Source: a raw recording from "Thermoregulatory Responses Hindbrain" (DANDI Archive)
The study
Hindbrain planes of pigment-deficient larval zebrafish were imaged one after another by two-photon microscopy while a heating laser delivered a slow, randomly fluctuating temperature stimulus and the tail was tracked.

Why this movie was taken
It is one recording of many, not chosen for what it shows, and may be uneventful. Fish21 (6 days old, mitfa -/-) is shown in one horizontal plane of the ventral hindbrain (9 of 30) for its whole recording. The single grey panel is pan-neuronal nuclear GCaMP6s (elavl3-H2B:GCaMP6s): round spots are neuronal nuclei, brighter when calcium rises. The vglut2a-mCherry channel is not shown. Pixels are 1 µm (field 400 µm). The 197 frames cover 0 to 493.3 s, about 2.5 s apart, each averaging 6 raw frames, so fast changes are blurred. Contrast is fixed; no motion or bleaching correction was added; the view may be rotated or mirrored. Laser warming runs throughout: about 22 °C at 0 s, 24.5 °C at 40 s, then roughly 25 to 27 °C. The tail is out of view; movements were detected in many bouts, including 17-24, 50-53, 106-113, 120-126, 141-149, 192-197, 207-216, 221-233, 256-260, 295-299, 323-327, 408-417, 434-439 and 471-474 s; small ones may be missed.

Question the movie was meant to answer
How, if at all, does activity of hindbrain neurons in this plane relate to temperature and to tail movements?

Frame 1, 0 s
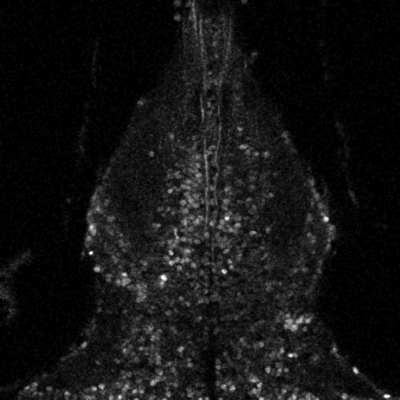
The larval hindbrain turns sensory input, including heat, into swim and turn commands. In zebrafish, trigeminal neurons sense skin warming and feed hindbrain circuits. Other work describes hindbrain neurons there that encode temperature or its rate of change, alongside motor-related cells and reticulospinal neurons that drive the spinal cord. Here a fluctuating heat stimulus and tracked tail bouts will test whether neurons in this ventral plane follow temperature, movement, both or neither. Because the GCaMP6s sits in nuclei, it reports calcium slowly, so brief firing should appear as a rise lasting several seconds.

The tissue narrows toward what is probably the spinal cord and widens at the opposite, probably rostral, end. Neuronal nuclei pack beside the midline and at the lateral margins, flanking dark regions that are probably neuropil and fibre tracts, where a nuclear indicator leaves little signal. Paired thin processes near the midline may be large descending axons, though a nuclear reporter should not label them strongly.

At about 22 °C, with no bout listed, most nuclei are dim and a few are bright, including scattered medial cells and a rostrolateral cluster on one side. One frame cannot separate ongoing activity from high expression, so this is a baseline only.

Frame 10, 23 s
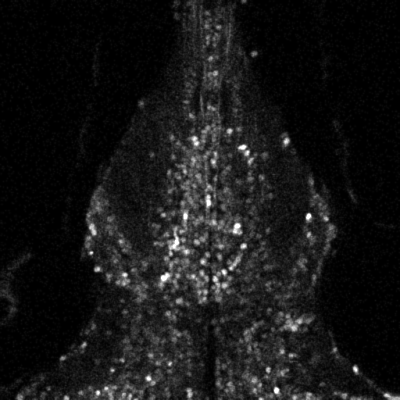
Many medial hindbrain neurons probably become active together as the fish begins to swim. Their nuclei stay mostly dim through 15 s despite the warming, then brighten on both sides of the midline by 20 s, within the 17-24 s bout, and reach nearly three times their resting level by 23 s. Such a bilateral rise fits recruitment of premotor and reticulospinal neurons, or feedback from movement. The slow nuclear reporter cannot give their firing order.

Not all of this is calcium. The paired axons fade while nuclei appear between them toward the spinal cord, so the tissue has probably shifted in depth, through movement or heating, bringing different cells into focus. A branched medial process brightens too, but it starts by 15 s, before the bout, and is not shaped like a nucleus, so refocusing is as likely as calcium there.

Temperature was rising too, so one bout cannot separate heat from movement. The delayed, abrupt onset favours a movement link over simple tracking of gradual warming.

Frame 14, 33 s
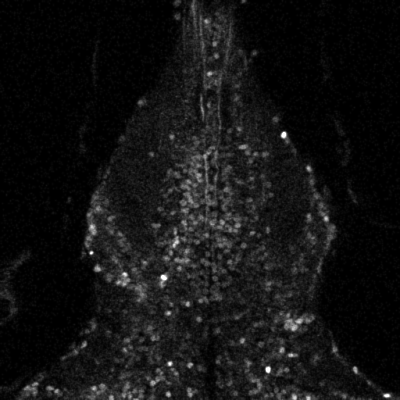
The medial hindbrain neurons that lit up with the bout are probably quietening as calcium clears from their nuclei. Most stay bright through 25 s, just after the bout ends, fade by 28 s and are dim by 33 s. The decline is staggered: a cell beside the midline has lost most of its signal by 28 s, while a midline pair holds until then and drops by 30 s. A several-second fall is plausible for nuclear GCaMP6s after firing stops. Because the fish was still warming, these cells do not simply track temperature, though a response to heating rate remains possible.

Focus again contributes: the paired axon-like processes sharpen as the nuclei fade, so the tissue is probably returning toward its earlier depth, and some cells may have left the plane. The branched process dims in place as well, which refocusing alone could produce. One medial cell rostral to it and the rostrolateral cluster stay bright, showing that the loss is not uniform; their signal could be sustained activity or high expression.

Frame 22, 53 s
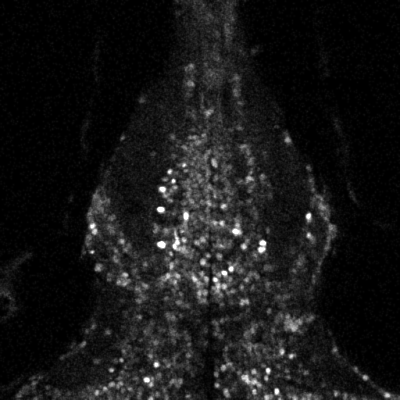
The medial hindbrain is recruited again with the second bout, but through a partly different set of cells. From 33 to 43 s most medial nuclei stay dim although the fish has warmed to about 24.5 °C, so warmth alone does not drive them. By 53 s, in the 50-53 s bout, many on both sides are about 2.5 times brighter. Alongside them a column of large nuclei at the lateral edge of the medial zone, on the branched process's side, lights up four- to six-fold; these cells had stayed dim in the first bout. A different ensemble suggests a different kind of movement, perhaps a stronger turn.

A pair of lateral nuclei on the opposite side leads: it is rising by 45 s and several-fold brighter by 48 s, before the listed bout. It could be preparing the movement or responding to heat, because the fish warmed from 24.5 to 26.6 °C between 40 and 50 s, the steepest rise so far. This bout therefore does not separate movement from heating rate. A smaller pair beside the midline also brightens modestly by 40-45 s.

The axons fade and two nuclear rows appear toward the spinal cord, so the depth shift has recurred with movement, and some newly bright cells may have moved into the plane.

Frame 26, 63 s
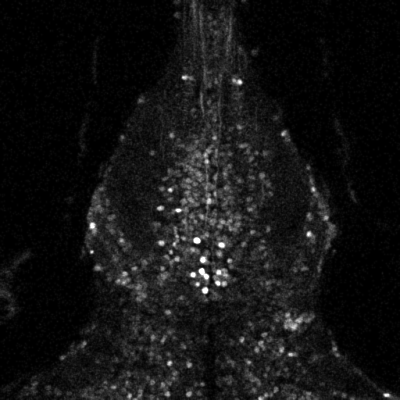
A different group of hindbrain neurons becomes most active as the bout-linked population quietens. The opposite-side lateral pair falls fast, losing most of its signal between 55 and 60 s, while the lateral column on the branched process's side is still well above rest at 63 s, perhaps reflecting longer firing on one side. A compact group straddling the rostral midline, already moderately bright during the bout, climbs from 58 s to about four times its resting level at 60-63 s, joined by a small symmetric pair beside the descending axons toward the spinal cord, which rises about five-fold.

The tail record shows a small movement at 63 s, so this activation need not be an after-effect of the first bout; it could prepare or accompany that second, weaker movement. A response to warming is less likely, since temperature fell from 26.6 to 25.6 °C between 50 and 60 s. Bilateral symmetry over such a distance suggests shared input.

The axons also sharpen by 60 s, so refocusing contributes. Yet medial nuclei were mostly dim at 33 s with the axons sharp, so depth alone is unlikely to explain the brightness.

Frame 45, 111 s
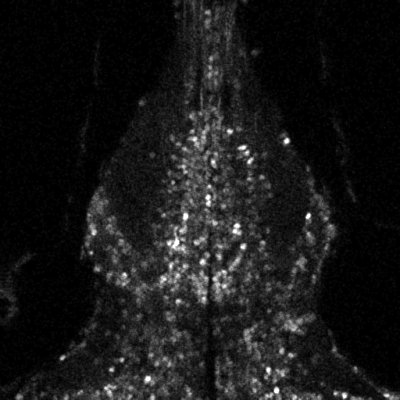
The medial hindbrain joins another strong bout after a long quiet spell. First, the rostral midline group and the small caudal pair fade by 68 s but do not simply switch off: both brighten again, peaking at 76 s just after a small tail movement at 74 s, and are dim by about 86 s. Their repeated, brief activation beside small movements fits a motor link better than sustained warmth. The wide medial population ignores those movements and stays dim through 103 s in a warm fish. At 111 s, inside the 106-113 s bout, it brightens more than three-fold on both sides. The large lateral column that lit up at 53 s is only weakly brighter, so this bout uses an ensemble more like the first. Temperature also rose from 25.6 to 26.5 °C between 100 and 110 s, so heating rate is not excluded.

The branched process and two bright spots rostrolateral to it are brightest at 65-73 s, while the wide population is quiet. Both then dim as the tissue drifts back, so depth is a better explanation than prolonged firing.

The midline axons blur and nuclei appear between them caudally at 111 s, so the depth shift again adds cells.

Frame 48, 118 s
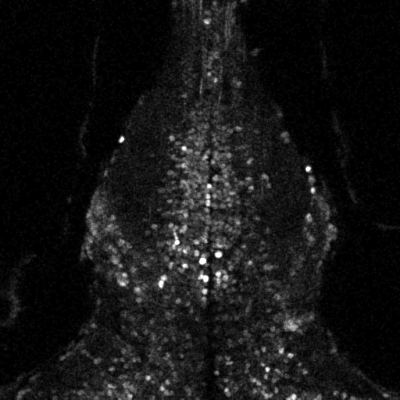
As the wide medial population quietens, the rostral midline group comes to the fore again. The opposite-side lateral pair fades by 116 s, whereas the column of medial nuclei on the branched process's side stays brighter, perhaps reflecting asymmetric motor drive or a tilted refocus. Two nuclei flanking the rostral midline, only moderately bright at 116 s, brighten sharply by 118 s with neighbours just rostral to them, about 5 s after the bout ended.

This resembles 58-63 s. In both cases a further movement follows within a few seconds, at 63 s and from 120 s, so preparation of the next movement explains the timing at least as well as release from inhibition after swimming. It did not follow the first bout by 33 s, when no further movement came, which also fits preparation. Two examples cannot decide, and a temperature response remains possible.

The two spots rostrolateral to the branched process brighten by 116 s, but depth is displaced then, so they say little about firing order. The axons sharpen and marginal cells exchange brightness, so refocusing contributes, but the midline cells brighten in place.

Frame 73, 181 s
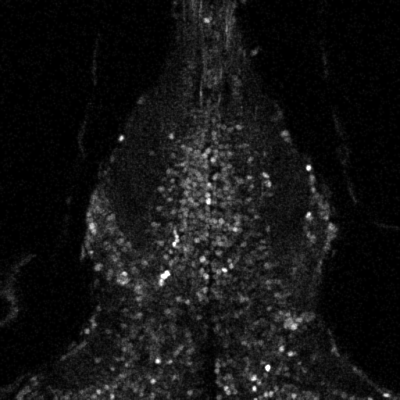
The rostral midline neurons are active in repeated bursts, often around movements that leave the wide medial population silent. They stay bright, at nearly four times rest, through the 120-126 s bout, fall by 131 s and rise again at 138 s, shortly before the 141-149 s bout, fading gradually to about 151-154 s. The small symmetric pair toward the spinal cord rises with them. Neither bout recruits the wide medial population: it keeps decaying through the first and barely changes in the second. Movements therefore seem to engage at least two different hindbrain groups.

Movement is not the whole explanation. The rostral group peaks again at 171 s, about 22 s after swimming and 7 s before a small movement at 178 s, and partly recovers around 164 s without any. Internal state, undetected movements or temperature input remain possible, although temperature was nearly steady at 26.6-26.7 °C from 160 to 180 s.

Depth drifts somewhat, peaking near 143 s after the midline cells have begun to dim, so it does not produce their rise and fall. The branched process and the spots rostrolateral to it brighten by 161 s with that drift, not with swimming. After the 178 s movement a few medial and lateral nuclei brighten weakly.

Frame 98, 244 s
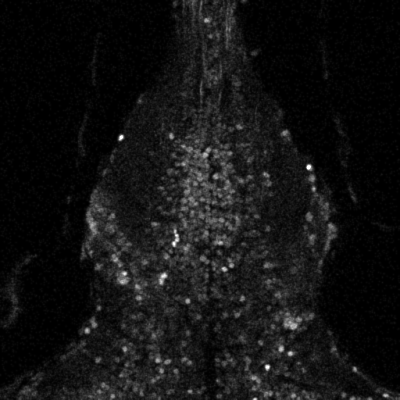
Swimming again recruits the wide medial population, but only in one of several bouts. In the 192-197 s bout medial nuclei on both sides brighten from 194 s and peak at 199 s, about three times their resting level, then halve by 201 s. Temperature was steady or falling slightly, 26.5 to 26.3 °C, so rapid warming was not needed.

The much longer swimming at 207-216 and 221-233 s leaves this population near rest. Duration therefore does not decide recruitment; vigour, turning or the form of the movement may.

The rostral midline group follows another pattern. It jumps to nearly four times rest at 204 s, with a small tail movement and with the symmetric caudal pair, declines but remains about twice rest through most of the long swimming, and goes quiet by 237-239 s, soon after it stops. It thus outlasts the wide population while the fish keeps making movements, and shows no post-swim burst by 244 s.

The branched process dims at 191 and 234 s, when a midline fibre comes into focus, and is bright again by 242-244 s. Its brightness follows depth more than swimming.

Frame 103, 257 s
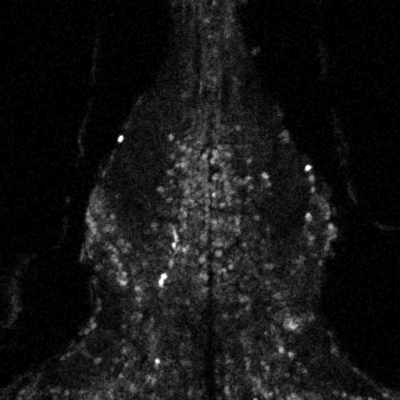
A few rostral midline neurons become active between two movements. One opposite-side pair is already bright at 244 s, peaks by 247-249 s and fades from 252 s. Several neighbours flanking the midline brighten abruptly at 252 s, then weaken by 254-257 s. The tail record shows a small movement at 247 s, so this burst comes about 5 s after one movement and 4 s before the 256 s bout; delayed feedback, preparation and spontaneous activity all fit, and the timing alone cannot choose. The two subgroups differ in timing, so they probably have partly separate drive.

At 257 s, about 1 s into the bout, a lateral nucleus on the opposite side and a few medial cells are brighter, but there is no wide recruitment yet. Slow nuclear calcium may still be rising, and the blurred axons show that the tissue has moved again.

A faint beaded strand now links the branched process to the two spots rostrolateral to it. Those may be one structure rather than two nuclei, which would explain why they brighten and dim together with depth.

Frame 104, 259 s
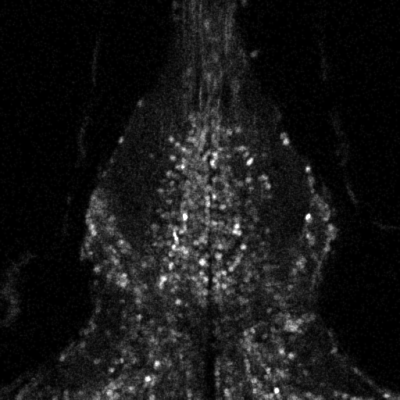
The medial hindbrain is probably recruited on both sides late in this bout, partly restoring the movement link that the 211-234 s frames had weakened. At 257 s most medial nuclei were only moderately bright. By 259 s, still within the 256-260 s bout, nuclei stand out along both sides of the midline, including a cell just caudal to the branched process, a roughly matching cluster opposite and the rostral midline group. The roughly 3 s lag after swimming began suits slow nuclear calcium, so the frame at 1 s was probably too early to judge recruitment.

Refocusing accounts for some of this. The descending axons sharpen, rostral nuclei become distinct, and the opposite-side lateral nucleus, the two spots by the branched process and a marginal cell all dim within one frame, faster than nuclear calcium usually clears. A strand of signal also appears opposite the branched process, probably brought into the plane. Persistence over the next frames would favour calcium, but a temperature contribution remains open.

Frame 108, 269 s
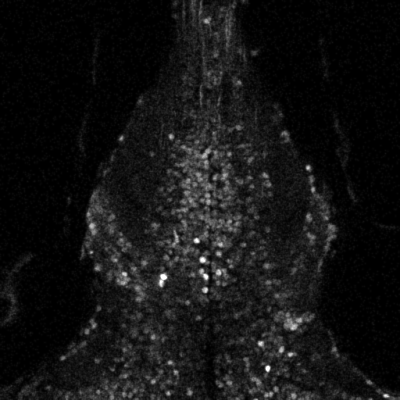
Activity passes from the bout-linked medial neurons to the rostral midline group. The cell just caudal to the branched process and the opposite-side pair stay bright at 262 s, supporting some real recruitment, then fade sharply by 264 s, when refocusing probably hastens the loss. A midline pair midway along the medial column holds from 262 to 267 s, so decay again differs between cells.

At 267 s rostral nuclei flanking the midline reach about four times rest, most strongly on the branched process's side, with one cell of the small caudal pair, and begin dimming by 269 s. They were already rising at 264 s. A small tail movement is recorded at 267 s, so this burst accompanies a new movement rather than only trailing the 256-260 s bout. The same holds for the bursts at 63, 76 and 204 s, which favours a link to small movements over obligatory release after swimming. The 171 s event, with no movement for several seconds, shows that movement is not the only trigger.

The two spots rostrolateral to the process brighten only at 269 s, after the midline group, so they do not simply share its drive.

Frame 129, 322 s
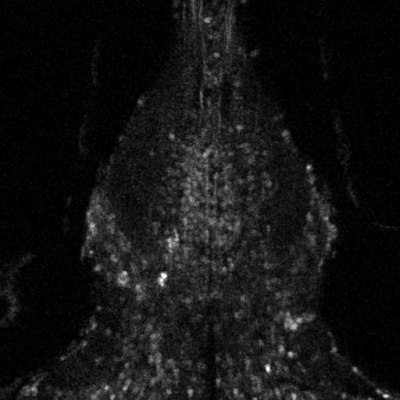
The rostral midline group fires once more with movement and then falls silent. It returns to about four times rest at 272 s, during a 272-275 s tail movement, fades by 279 s and is dim by 287 s; a brief movement at 281 s brings back almost nothing. The 295-299 s bout raises it only modestly, about two-fold from 294 to 300 s, and it is dim by 305 s. Its response therefore grades with something other than the mere presence of movement.

The wide medial population stays at rest through that whole bout and for several seconds after it, so this is a real absence of recruitment rather than a slow peak that was missed.

A small pair beside the midline, opposite the branched process, brightens by 277 s, weakens by 287 s, is bright again at 294-297 s, and varies weakly afterwards. Separately, three widely spaced medial cells on the branched process's side brighten together at 312-315 s, two- to four-fold, before the small movement at 318 s and without wide recruitment; they probably share an input unrelated to swimming.

At 322 s, near the next bout's onset, nuclei blur as the tissue shifts, so the brighter signal around the branched process is uncertain evidence of calcium.

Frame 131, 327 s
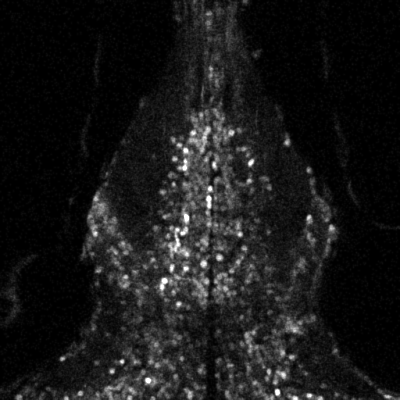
Swimming probably recruits the medial hindbrain on both sides again. At 322 s, just before the 323-327 s bout, medial nuclei are dim and blurred. By 325 s the lateral medial columns, the cell just caudal to the branched process and a lateral nucleus opposite are brighter, and by 327 s the population is about three and a half times its resting level, as strong as at 113 or 199 s. The rise within about 2-4 s of the onset contrasts with the 295-299 s bout, which recruited nothing at any point, so bouts differ in kind or strength.

The midline pair midway along the column is still weak at 325 s and bright at 327 s. It was also slow to fade after 262 s, so it may be driven later. Nuclei flanking the rostral midline brighten by 327 s too, but less than the wide population and without the small caudal pair.

The process's side looks stronger, perhaps a turn-related bias or a tilted plane. Refocusing contributes: nuclei and the midline sharpen while a rostrolateral cluster opposite fades. Temperature changed little between the 320 and 330 s readings, 25.8 to 26.1 °C, which favours movement.

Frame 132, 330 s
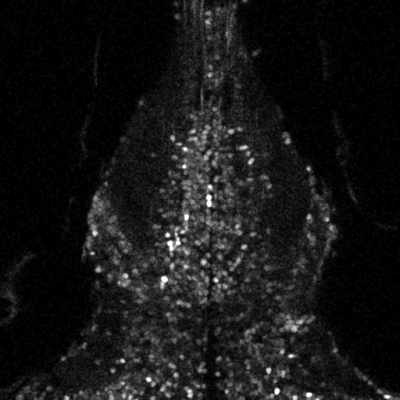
The bout-linked medial neurons probably start to quieten within about 3 s of the bout's end, but at different rates. The lateral column caudal to the branched process has lost much of its brightness by 330 s, as have a midline cell toward the spinal cord and the pair flanking the rostral midline. The midline pair midway along the column stays bright, as it did after 262 s, so prolonged firing or slower calcium clearance there looks repeatable. The cell just caudal to the process and an opposite-side lateral nucleus also persist, supporting real recruitment in these cells.

Refocusing probably hastens the losses, because the descending axons sharpen. The spots along the lateral side of the branched process are brightest now. They were also bright just after the first bout, at 25 s, so they may be late-firing cells rather than only a product of the depth shift.

The rostral midline group is fading with the rest and shows no separate burst. Its earlier bursts usually lay close to a further small movement, and none is recorded here. Temperature's role remains unresolved.

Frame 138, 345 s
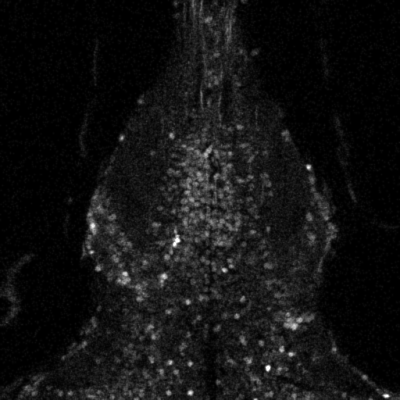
The medial hindbrain settles into quiet after swimming, and the rostral midline group stays silent through 345 s, 18 s after the bout ended. Unlike the bursts at 63, 118 and 267 s, which lay close to a further tail movement, no movement is recorded here. That supports a link to small movements and argues against an obligatory rebound after swimming. The quiet also holds while temperature climbs from 26.1 to 27.1 °C between 330 and 340 s, so neither population responds plainly to that warming.

The midline pair midway along the column drops sharply by 332 s and merges with its neighbours by 335 s; the cell just caudal to the branched process fades alongside it. Midline fibres sharpen at 335-337 s, so a depth shift probably adds to the loss.

One lateral nucleus opposite the process brightens at 332 s, holds through 337 s and fades by 342 s, perhaps a single cell firing late. It coincides with the warming, but it was also bright in the first 15 s at about 22 °C, so it is not simply a warmth cell. The spots beside the process fade over about 7 s, as firing cells would. The process itself sharpens again by 340 s with no listed movement, probably through slow drift in depth.

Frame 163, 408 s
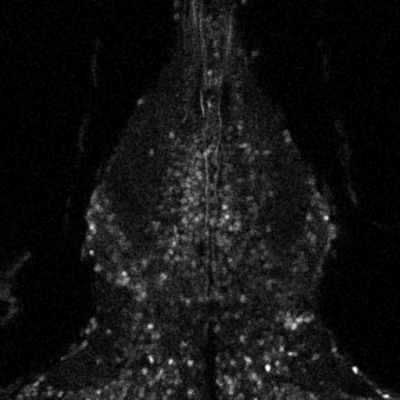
The medial hindbrain stays quiet through its warmest minute. From 345 to 405 s its nuclei remain modestly and evenly bright, with no wide recruitment, although temperature reaches 27.0-27.2 °C at 350-360 s and then falls to 25.1 °C by 400 s. Sustained warmth and slow cooling are therefore poor drivers of the wide population. The only movement recorded is a small one at 349 s, and the rostral midline group answers it weakly and briefly, at 347-350 s.

Smaller groups act on their own. The small pair beside the midline, opposite the branched process, is bright at 350 s and again at 365-370 s, weaker at 378 s and brighter again by 395-398 s. Two of the three widely spaced cells that brightened together at 312-315 s do so again at 375-378 s, with no movement listed. Spontaneous firing or an unmeasured input is plausible for both.

At 395 s the tissue lurches in depth without recorded swimming, so such shifts do not need a detected bout. At 408 s, as a bout begins, two medial nuclei on the pair's side and several far-rostral nuclei stand out. They may be early recruits, but the midline fibres sharpen while the pair and the branched process fade, so a depth shift explains much of the change.

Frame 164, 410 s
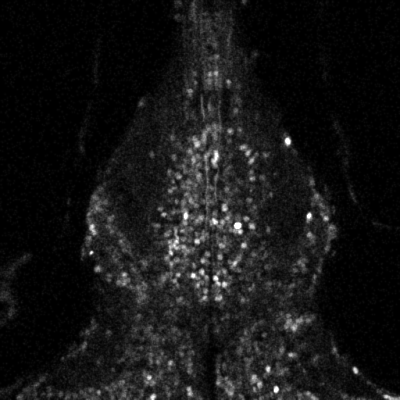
Swimming probably recruits the medial hindbrain again, more abruptly than in most earlier bouts. Within one frame, about 2 s into the 408-417 s bout, nuclei brighten along both sides of the midline to about two and a half times rest, including the rostral midline group and a very bright lateral nucleus opposite the branched process. The midline pair midway along the column is hardly brighter yet, consistent with later drive.

The cause is less clear than the onset. Temperature rose from 25.1 to 26.9 °C between the 400 and 410 s readings, one of the steepest rises since 50 s, so heating rate and swimming coincide here. Recruitment at 199 s under nearly steady temperature and the quiet during the 330-340 s warming still favour movement. Such rapid recruitment also shows that the lack of it around 297 s is not explained by slow nuclear calcium; bouts probably differ in strength or type.

Refocusing contributes: far-rostral nuclei fade or exchange, nuclei appear between the caudal axons, and the strand seen at 259 s returns. One of the two possible early recruits at 408 s is already lost, so depth may explain it.

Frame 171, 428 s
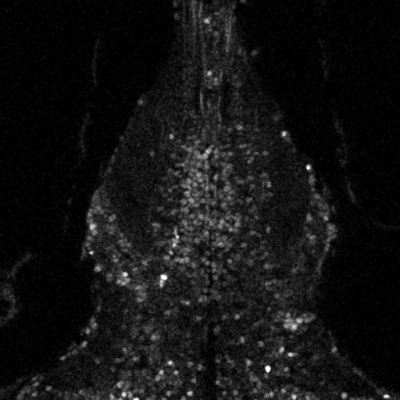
Swimming probably drives medial hindbrain neurons in a staggered sequence, and most quieten soon after it ends. Recruitment broadens on both sides at 413-415 s, to about three and a half times rest, but the very bright lateral nucleus opposite the branched process weakens by 415 s and is lost by 418 s, while the column on the process's side stays strong. By 423 s most medial nuclei are much dimmer, and by 425-428 s they are low and even.

The midline pair midway along the column rises at 413 s, peaks at 415-418 s and fades by 423-425 s, again suggesting late drive.

The rostral midline group dips at 418 s, rises again at 420-423 s with the small symmetric pair toward the spinal cord, and is quiet by 428 s. A small tail movement at 421 s coincides with this second rise, while the wide population goes on fading. The two populations thus separate again: one marks the strong bout, the other also marks the small movement that follows.

The two spots rostrolateral to the process brighten at 415-418 s and persist at 428 s, but the depth shift at 415-418 s, which also changes the marginal cells, could explain that rise.

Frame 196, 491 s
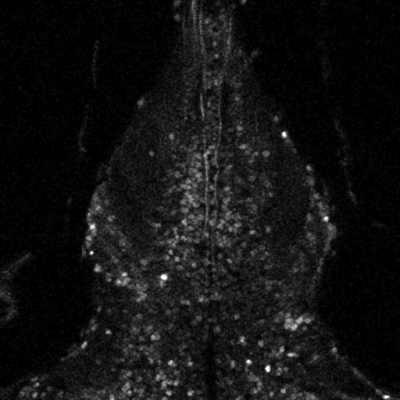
The medial hindbrain separates its two kinds of response once more. In the 434-439 s bout rostral midline neurons rise to just over twice rest at 435-440 s and are dim by 448 s, while the wide population barely changes. The 471-474 s bout does the reverse: medial nuclei on both sides brighten at 473 s and peak at 476 s at about 2.4 times rest, with the rostral group only about two-fold. The midline pair midway along the column peaks later, at 478 s. Depth stays close to that of neighbouring quiet frames and the axons remain visible at 476 s, so this recruitment is hard to explain by refocusing.

A small movement at 482 s is again marked by the rostral group and the caudal pair, at 483 s, without the wide population. Yet both also rise briefly at 456 s with no recorded movement, so the rostral link is statistical rather than fixed. The three widely spaced cells active at 312-315 s brighten together at 440 and 456 s too.

By 491 s all are quiet, the midline axons sharpen and the branched process fades as the tissue drifts. Overall, medial activity follows particular movements far better than temperature, which stayed between 25.1 and 27.2 °C after 50 s, although responses faster than its 10 s readings remain untested.

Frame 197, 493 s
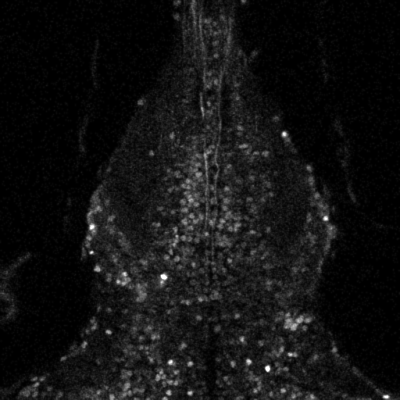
The medial hindbrain ends the recording quiet: between 491 and 493 s no group of neurons switches on, about 10 s after the last small tail movement at 482 s and with heating still running. Medial nuclei on both sides keep a low, fairly even signal, and the rostral midline neurons show no collective rise. This adds one more moment when a warm, apparently still fish does not recruit the wide population.

The small differences are better explained by depth than by firing. Many medial nuclei become crisper, the midline fibres can be followed further rostrally, and the branched process partly reappears within one frame, supporting the view that its brightness is a poor guide to calcium.

The bright spot rostrolateral to that process is still among the brightest. Over the recording it has waxed and waned about three-fold, largely with depth, so a strongly labelled structure drifting through the plane now seems likelier than sustained firing. Temperature is about 26 °C, nearly 4 °C above the start, yet the medial cells are as dim as then.

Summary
The larval hindbrain combines sensory input, including heat, into swim commands. In zebrafish generally, reticulospinal neurons carry those commands to the spinal cord, with different subsets active for steering and forward swimming [PMC10545542]; this label cannot identify them. A wide medial population lay near rest through most of the recording and brightened bilaterally, about 2.4- to 3.7-fold, in eight bouts: 17-24, 50-53, 106-113, 192-197, 256-260, 323-327, 408-417 and 471-474 s. It then lost most of that rise within about 5 s, as expected when nuclear calcium clears. It did not respond to swimming at 120-126, 141-149, 207-233, 295-299 or 434-439 s. A rostral midline group, often with a small symmetric pair far caudally, joined most strong bouts but also brightened around small movements, at 63, 76, 138-146, 204, 267, 272 and 420 s, and sometimes without any, as at 171 and 456 s.

The imaged depth moved repeatedly, so some apparent recruitment is cells entering the plane. Depth is not the main cause: the wide population brightened at 410 and 476 s near its resting depth and stayed dim at 70 and 395 s, when depth was most displaced.

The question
Activity in this plane relates clearly to tail movement and little, if at all, to temperature. About 100 of 500 sampled nuclei follow the movement record, where almost none do when it is shifted in time. The link is selective: some bouts recruit the wide population, others only the rostral group. Nuclear calcium is too slow to separate commands from feedback. Sustained warmth is a poor explanation, because the wide population stayed quiet at the warmest readings, 27.0-27.2 °C at 350-360 s. Heating rate is harder to exclude: the two steepest rises after 40 s, about 2 °C each, coincided with the bouts at 50 and 408 s. Yet recruitment at 199 and 259 s came with nearly steady temperature, and smaller rises at 230-240 and 280-290 s recruited nothing. A screen against temperature, allowing for movement and depth, left at most a few candidate cells, one beside a structure that changes with depth. Temperature is known here only every 10 s, so faster coding is untested. Three other fish heated the same way also showed more active cells near tail movements than away from them.

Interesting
1. The two populations mark different movements. Rostral midline onsets fell within 3 s of a movement onset in 14 of 22 cases, against about 30% by chance, and included small movements that the wide group ignored. They may signal readiness or weak drive, while the wide group carries stronger or turning swims. Confidence is moderate to high on the dissociation, low on cause. Test by comparing tail angle and vigour per bout with cell traces.

2. The 50-53 s bout recruited a large lateral column that no other bout engaged strongly, and an opposite-side pair began rising about 5 s before it, during the steepest warming. This could be a heat-evoked turn or escape-like movement, or chance. Confidence is low, because it happened once. Test with repeated heat steps.

3. Depth drifts partly with temperature as well as movement: in frames without wide activity a depth measure correlated modestly with temperature (r about 0.4), and shifts occurred without recorded swimming, as at 395 s. Warm tissue can nonetheless return close to its starting depth, as at 493 s. Confidence is moderate. Test with a structural marker imaged in volume, with heating in paralysed fish.

